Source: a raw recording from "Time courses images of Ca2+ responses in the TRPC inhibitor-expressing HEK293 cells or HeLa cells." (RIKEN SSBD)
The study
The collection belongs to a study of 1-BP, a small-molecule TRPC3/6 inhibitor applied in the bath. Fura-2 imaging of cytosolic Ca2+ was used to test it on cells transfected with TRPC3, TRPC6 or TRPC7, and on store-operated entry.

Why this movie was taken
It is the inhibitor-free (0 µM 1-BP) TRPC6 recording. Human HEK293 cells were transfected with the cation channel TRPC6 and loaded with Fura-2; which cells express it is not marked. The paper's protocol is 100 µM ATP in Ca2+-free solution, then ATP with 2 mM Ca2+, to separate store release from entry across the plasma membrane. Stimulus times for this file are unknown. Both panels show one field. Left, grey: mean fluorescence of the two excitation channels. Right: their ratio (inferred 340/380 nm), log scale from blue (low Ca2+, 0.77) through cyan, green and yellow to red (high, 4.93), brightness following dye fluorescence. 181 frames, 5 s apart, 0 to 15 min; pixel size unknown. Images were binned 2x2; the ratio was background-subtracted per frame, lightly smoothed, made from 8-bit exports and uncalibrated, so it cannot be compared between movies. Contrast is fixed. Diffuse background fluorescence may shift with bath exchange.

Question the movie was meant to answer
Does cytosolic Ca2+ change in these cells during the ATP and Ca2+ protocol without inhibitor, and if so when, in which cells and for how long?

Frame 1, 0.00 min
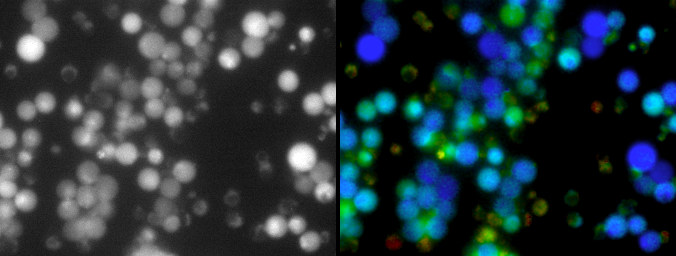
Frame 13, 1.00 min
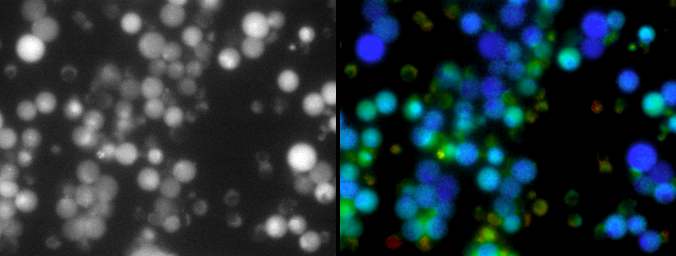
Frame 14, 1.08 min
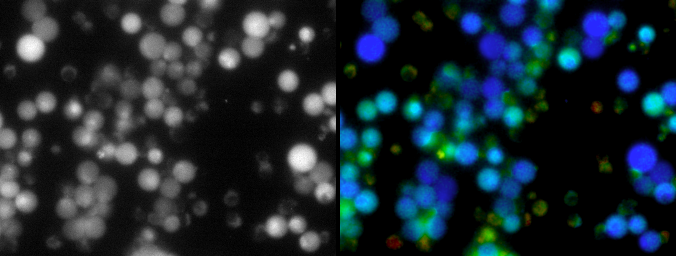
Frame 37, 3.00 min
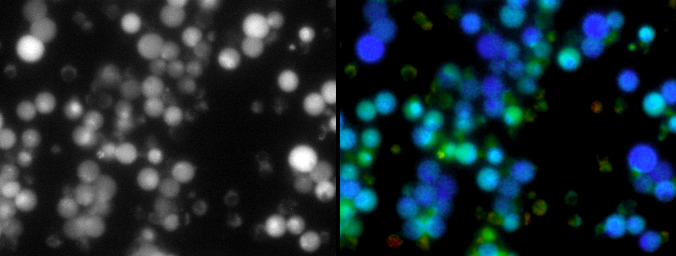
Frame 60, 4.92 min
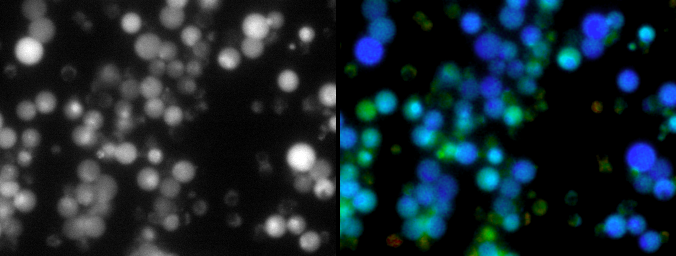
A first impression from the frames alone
Dead remnants may report bath Ca2+ and time its removal and return. Seen: the round body and the star-shaped fragment start at a high ratio, drift lower over about 3 to 6.4 min, reach their lowest values around 6.0 to 6.8 min, and climb again from about 7.25 min to a high plateau by about 9 min. Established: dye left in a permeable remnant can equilibrate with the bath, because no pumps keep Ca2+ low. Inference: external Ca2+ was probably low from the 1.08 min exchange and returned near 6.50 min. The surge would then be mainly Ca2+ entry after Ca2+ return, not ATP-driven release. The notes left this open and suggested external Ca2+ might already be back at 5.3 min. The remnants are dim, so shifting haze or background subtraction could produce the same trend.

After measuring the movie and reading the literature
Dead-looking scraps may sense bath calcium
In one movie, 16 of 16 dim, dead-looking scraps lost and then regained a high calcium signal, turning upward as or just after the living cells surged, which suggests that bath calcium came back then but does not show whether the stimulant ATP arrived at the same time.

Three decisive tests could not be run: there is no solution log, no raw channel data and no viability dye. The pattern also repeats in 0 of 2 other movies. What follows is one field of one movie.

Dying cultures leave scraps that still hold some Fura-2. A scrap that cannot pump Ca2+ should follow the Ca2+ around it. The first reader saw two scraps do so and used them to time bath Ca2+.

The pattern is real in this file. Sixteen of 16 dim bodies, chosen by appearance before plotting, fall to 0.59-0.80 of their starting ratio by 6.0-6.4 min and then rise 1.26-2.21 fold. An automatic search found nine, largely the same bodies, and all nine do it. A sustained rise starts at frame 80 in six bodies and at frames 81-85 in ten, as or just after the living cells' median onset, frame 80.

Could processing make it? A uniform background error could not: the brightness gradient within a body falls and recovers in 12 of 12 tested, and 6 of 7 equally dim rims of living cells do not fall. Uneven haze is less fully excluded, though neither change correlates with local haze. The 2x2 binning, smoothing, 8-bit export and my colour decoding could distort sizes, but should not create an opposite trend in scraps and living cells.

The rise looks like true Ca2+: F380 drops in 16 of 16 and F340 grows in 11. The fall is weaker: F340 drops in 16, but F380 grows in only 5, so dye loss or bleaching may contribute. The fall steepens at about 4.5 min; this late part exceeds the end-of-movie drift in 16 of 16, the early part in 12. I would not date Ca2+ removal to 1.08 min.

Other points against: the scraps stay above living cells' low ratios, they keep dye for 15 min, and r30 decays to 0.53 of its plateau as a living cell might. The one TRPC7 fragment jumps at Ca2+ return and ignores ATP, but does not fall beforehand; TRPC3 has no lasting scrap.

That the surge is mainly entry does not follow. It takes in 44 of 48 cells with a 22.5 s rise. ATP release in TRPC3 and TRPC7 takes in 47/51 and 35/41 cells in 5 s; Ca2+ return takes in 31/51 and 26/41 in 110 and 85 s. A mixture fits best, but cause is untested.

The nearest paper opened, PMC9266111, reports averages; the passages read do not mention remnants. The principle is ordinary; only its use here is new.

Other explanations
1. ATP reaches the cells at about 6.5 min together with Ca2+, so the surge mixes release and entry. For: 44/48 cells, fast rise, and only 6/48 exceed 1.3x before 5 min. Against: slower rise and longer decay than release in the other two movies (127.5 s half-decay against 65 and 75 s); different dishes. Untested: ATP timing. 0.5. Release with no Ca2+ change: 0.15; the lasting plateau of remnants speaks against it, r30 for it.
2. Dye in a store-like compartment of the remnants, which empties and refills. For: slow change, retained dye. Bath-driven but blurs removal time. 0.35, overlapping the main account. Untested.
3. Background or haze. Against: gradient test (12/12), most rims (6/7), no correlation of fall or rise with local haze (p 0.51, 0.32), and the 5 bodies at least 20 px from bright cells behave alike (fall 0.73-0.81, rise 1.26-1.76; the distance mask is unreliable for bodies bright enough to count as cells). Limit: the gradient does not cancel uneven haze. 0.05 for the rise, 0.2 for the early fall.
4. Bleaching or loss of a 340-weighted, Ca2+-insensitive component. For: in the fall F340 drops in 16/16 but F380 rises in only 5/16; late drift at constant conditions. Against: late fall steeper than late drift in 16/16, sharp reversal. 0.3 as a contributor to the fall, 0.1 as all of the fall, cannot make the rise.
5. Some bodies are damaged but living. For: r30 and partly T113 decay. 0.25 for a few of the 16, below 0.1 for all.

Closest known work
Nearest opened: PMC9266111 (passages), same protocol and channel with population averages; no remnant traces in the passages read. Left as new: only the use of remnants in this file to time bath Ca2+.
PMC7322130 (passages opened): background subtraction error can double a Fura-2 ratio; same artefact risk, no remnants.
PMC2763293 (passages opened): routine Fura-2 background handling and Ca2+-free solution; nothing on dead cells found.
PMC8688924 (abstract opening only): permeabilised cells for mitochondrial Ca2+ retention; deliberate, different readout.
PMC12917146 (abstract opening only): indicators anchored to cells to report extracellular molecules; deliberate sensor, not debris.
That dye in a permeable cell follows bath Ca2+ is the basis of in-situ calibration (established knowledge, not looked up).

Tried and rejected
- Uniform background error as the whole cause: rejected by the gradient test (12/12) and 6 of 7 rims; uneven haze only indirectly tested.
- Hand-picking bias: automatic search gave 9 of 9.
- Drift, repeated frames, widespread clipping: rejected.
- Decline starting at the 1.08 min step: not established; the early fall beats late drift in only 12/16 and the gradient falls in only 10/16 at 3-4.4 min.
- Two-line turn fits as precise timing: rejected, they scatter over frames 73.5-80.5; the sustained-rise test was used instead.
- A fourth movie (store-operated entry): guessed name not in the list.
- Searches for remnants used as bath Ca2+ sensors: no match among returned titles and abstract openings.

